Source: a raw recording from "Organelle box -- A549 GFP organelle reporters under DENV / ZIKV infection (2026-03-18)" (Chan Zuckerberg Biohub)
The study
Live A549 human lung adenocarcinoma cells, each well carrying one GFP-tagged organelle marker, were imaged in 3D every 6 hours on a spinning-disk confocal, in two uninfected replicate wells, one Dengue-infected well and one Zika-infected well. The collection lets organelle markers be compared across these conditions over time.

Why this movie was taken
It is one uninfected control field (well A6), one of 18 uninfected fields with this marker; nobody chose it for what it shows. Left: GFP-tagged RAB11A, a marker for recycling endosomes, as the archive's maximum projection, which may not span the whole cell depth. Right: label-free phase of the same field, one plane, reconstructed from brightfield. No virus was added to this well. There are only 4 frames, at 0, 6, 12 and 18 h after the first; 0.353 µm per pixel. Cells can move, divide or detach unseen between frames. GFP is reduced in size and shown with gamma 0.7 and fixed contrast; the brightest parts can saturate. Bleaching, drift and focus are uncorrected. Fields of one well may overlap and are not independent replicates.

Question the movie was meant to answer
Without virus, how do the RAB11A signal and the cells' number, shape and arrangement compare across the four time points?

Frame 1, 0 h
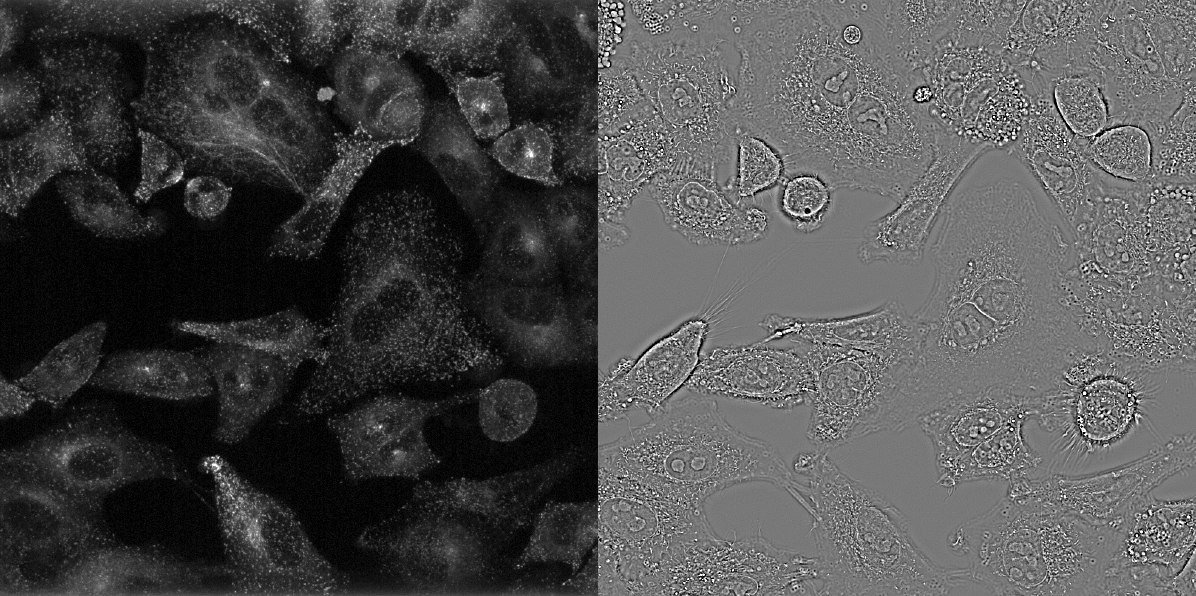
A549 cells, an epithelial-like lung cancer line, continually internalise surface membrane and receptors and send much of it back. RAB11A, a small GTPase, helps run the slower return route. In its GTP-bound form it sits on recycling endosomes and recruits effectors that couple them to microtubule motors and myosin V. In many cells these endosomes gather around the centrosome and send carriers outward. With no virus added, this well tests how much that organisation and the cell layer change on their own over 18 h.

At the start the layer is subconfluent, with crowded cells bordering open substrate. RAB11A marks fine puncta over a dimmer haze, probably cytosolic protein, and is largely excluded from nuclei. Its arrangement differs between cells: several compact cells hold one bright juxtanuclear focus, consistent with a pericentrosomal recycling compartment; one large cell with two nuclei has a bright dot between them plus long curved lines, perhaps tubules or carriers strung along microtubules; another, thinly spread, scatters puncta to its margins. One tapered cell concentrates them at its tip, which could reflect polarised delivery or simply thicker cytoplasm there.

Two small cells lie within a few micrometres of each other, each with a bright RAB11A crescent on the side facing its partner. They are probably finishing cytokinesis, when RAB11 endosomes are known to move to the furrow and midbody (PMC3310825), though no chromosome or midbody marker confirms it. Two other adjoining compact cells, each with a bright focus, could be slightly older daughters. A larger rounded cell tethered by radiating retraction fibres may be in mitosis, but no chromosomes are resolved, so detachment remains possible.

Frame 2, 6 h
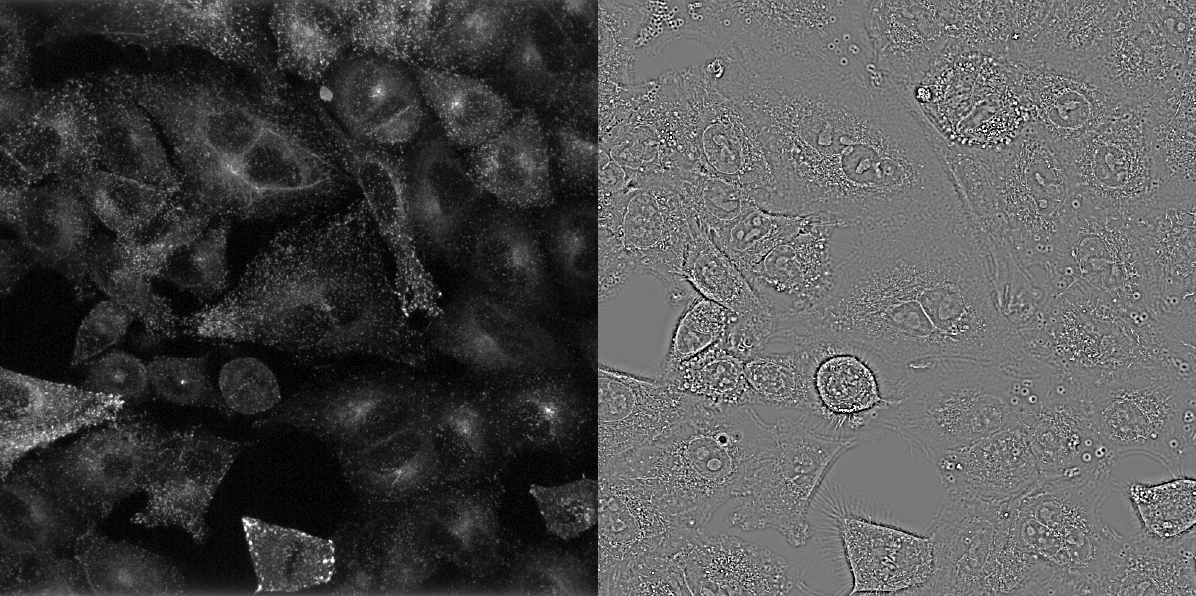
The A549 layer has closed much of its open substrate over six hours, from about 13% of the field to about 4%, probably through migration, spreading and some division. Direct evidence of division is an angular, still adherent cell bordering a gap: a bar about 14 µm long and 3 µm wide crosses its middle, excludes RAB11A and has the coarse texture of condensed chromosomes. It is probably a metaphase plate seen edge-on. No nuclear outline is visible, retraction fibres fringe the cell, and RAB11A puncta line its cortex and crowd its corners.

The large central cell, recognisable by its paired nuclei, has changed from broad to tapered, and its RAB11A crowds one end at about twice the level beside the nuclei. Tips of other tapered cells are similarly enriched. That recurrence fits recycling endosomes being sent toward an active edge, where in other migrating cells they return integrins (PMC5739595), but thicker cytoplasm or a retracting tail would look alike, and the angular cell shows that mitotic retraction can also leave RAB11A at corners.

The two compact neighbours seem to have flattened, as recent daughters would, without proving it. The tethered round cell is gone and flatter cells occupy its place, consistent with mitotic exit, while another round cell with retraction fibres has appeared elsewhere. Many spread cells show a juxtanuclear focus, some with radiating signal, as expected for endosomes gathered along centrosomal microtubules.

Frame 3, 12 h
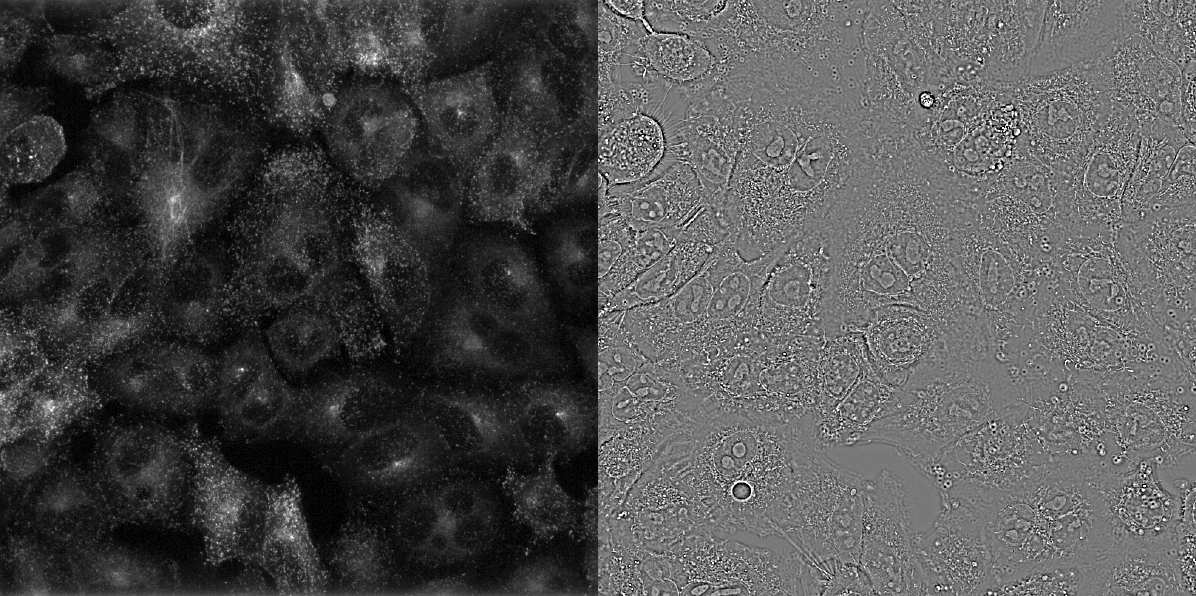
The A549 layer has nearly sealed itself, leaving one sizeable gap and about 1% of the field open, and several cells that were tapered beside open space have broadened among neighbours. In the central cell with paired nuclei, RAB11A crowding has moved rather than vanished: the formerly enriched end is now ordinary, while the opposite side of the cell, now among neighbours, holds about twice the signal beside the nuclei. The bright tapered cell at the layer's edge of view has lost its marked tip and now holds a central focus. Enrichment at a margin is therefore reversible, but it does not require open substrate; redirected delivery and local cytoplasmic thickness both remain possible.

A neighbouring large cell, followed by its two nuclei with matching nucleoli, has strengthened a RAB11A focus it already had at 6 h, then with threads around the nuclei. The focus is now about ten times the cell's median signal, against five before, and lies away from the nuclear junction with lines running some 40 µm toward the margin. These may be recycling tubules or carriers strung along microtubules.

Where the angular cell showed a probable metaphase plate, two bright spread cells now lie side by side; they could be its daughters, although one may be a neighbour. The compact round cell has also gone, with flatter cells in its place, consistent with division followed by respreading. A new rounded cell with retraction fibres may be in mitosis.

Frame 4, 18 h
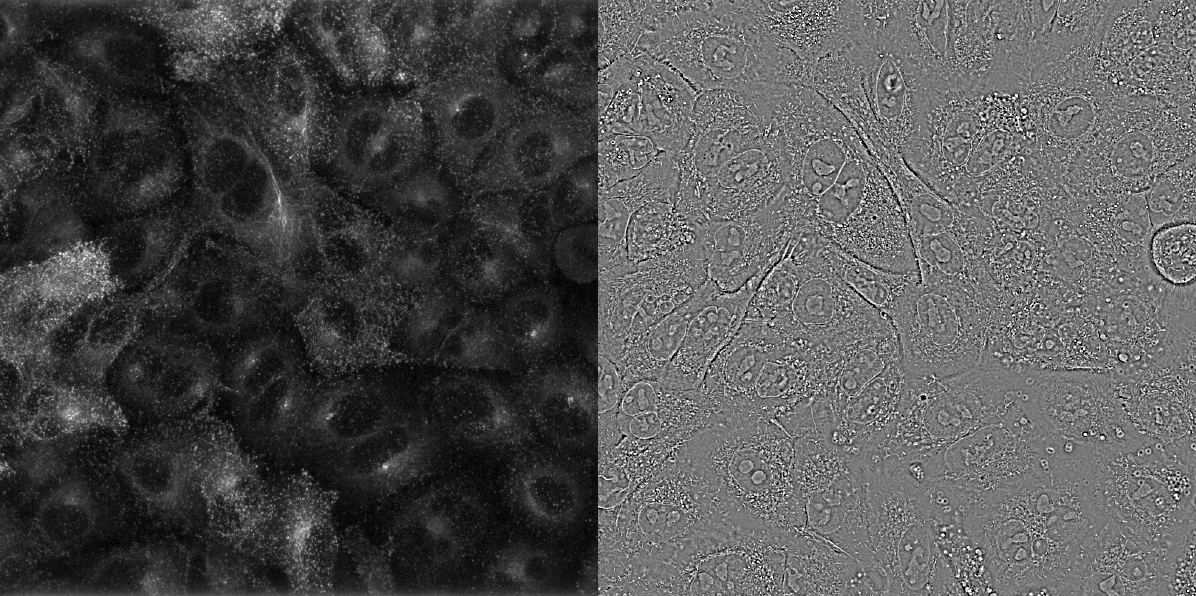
The A549 layer is now essentially continuous: cells have spread into the last sizeable gap near the bottom, yet they keep rearranging. Long, sharp borders and narrow tapered cells run through the upper centre, suggesting tension, crowding or overlap between neighbours.

The large cell with radiating RAB11A lines is probably recognisable by its adjoining nuclei and has shifted toward the right. Its compact focus has become a stretched bundle curving along one side of those nuclei, ending in a fine spray. Recycling tubules or carriers aligned on reoriented microtubules would explain this, though microtubules are unlabelled. Several flatter cells below still hold small juxtanuclear foci, so this remodelling is not layer-wide. Cells also still differ strongly in brightness, probably through unequal expression.

The left-edge round cell has gone, with flat cells in its place, again fitting mitotic exit. Another, dim in RAB11A, has appeared at the right edge; mitosis or detachment could explain it. Uninfected cells therefore vary considerably in both layer density and RAB11A arrangement.

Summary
RAB11A directs the slower route by which internalised membrane and receptors return to the surface; elsewhere, its endosomes are known to travel on microtubules and often gather near the centrosome. Here, uninfected A549 cells rearranged that compartment while closing their layer.

At 0 h, crowded cells bordered open substrate, with RAB11A in scattered puncta, juxtanuclear foci, curved lines in one large cell and a bright tip in a tapered one. By 6 h, cells had filled much of the central gap, and several tapered or angular cells held puncta at tips or corners. By 12 h, one sizeable gap remained and many neighbours had broadened; some tips had lost their enrichment, but in the central cell it had moved to another side. By 18 h, the layer was nearly continuous, with long borders and narrow cells between broad ones.

Migration, spreading and division probably all contributed. At 0 h, two small cells with facing RAB11A crescents were probably finishing cytokinesis; at 6 h, an angular cell held a probable metaphase plate that excluded RAB11A. Rounded cells appeared in different places at every time point and flatter cells later occupied several sites, consistent with mitotic exit, although no cell was followed through division. Foci, scattered puncta and linear arrays coexisted at the end.

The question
Partly answered. Open substrate falls from about 13% of the field at 0 h to 4%, 1% and almost none; three other uninfected fields, including two from the second well, also close most of their gaps. A by-eye count rises from roughly 40 nuclei at 0 h to roughly 60 at 18 h, but some cells have two or more nuclei, edge cells are uncertain, and division cannot be separated from immigration. Cells bordering gaps were often tapered at 0 and 6 h; broad shapes dominate at 12 and 18 h, with some narrow cells persisting. RAB11A stays punctate and largely excluded from nuclei throughout, but its positioning and brightness vary strongly between cells. Mean RAB11A signal over cell-covered area rises only about 13% here and goes up or down by about 10% in the other uninfected fields, so there is no consistent trend; cell turnover, bleaching, focus and projection depth confound it anyway. A few fields cannot establish typical uninfected behaviour.

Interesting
1. One large cell, followed by two nuclei with matching nucleoli, keeps a bright RAB11A focus but rearranges the lines around it: curved lines at 0 h, perinuclear threads at 6 h, a stronger radiating focus at 12 h and a stretched bundle at 18 h. Recycling tubules may follow reorganised microtubules. I am fairly confident of the change, less of its cause. Image tubulin and centrosomes every few seconds to minutes; apply low-dose nocodazole.

2. RAB11A crowds tips or corners of several cells at 0 and 6 h. Free edges are not required: the central cell's crowding moved to a side among neighbours at 12 h, and the probable metaphase cell had bright corners. Delivery, thicker cytoplasm and retraction all remain possible; confidence in any cause is low. Normalise to a cytosolic marker, reopen gaps and track integrin recycling.

3. A granule-laden cell with two nuclei keeps its refractile bodies throughout: a dense cluster plus a peripheral ring at 0 and 6 h, mainly the one-sided cluster by 12–18 h. These could be lipid droplets, lamellar bodies or vacuoles; persistence is fairly secure, identity unknown. Stain neutral lipid and LAMP1, then use correlative electron microscopy.

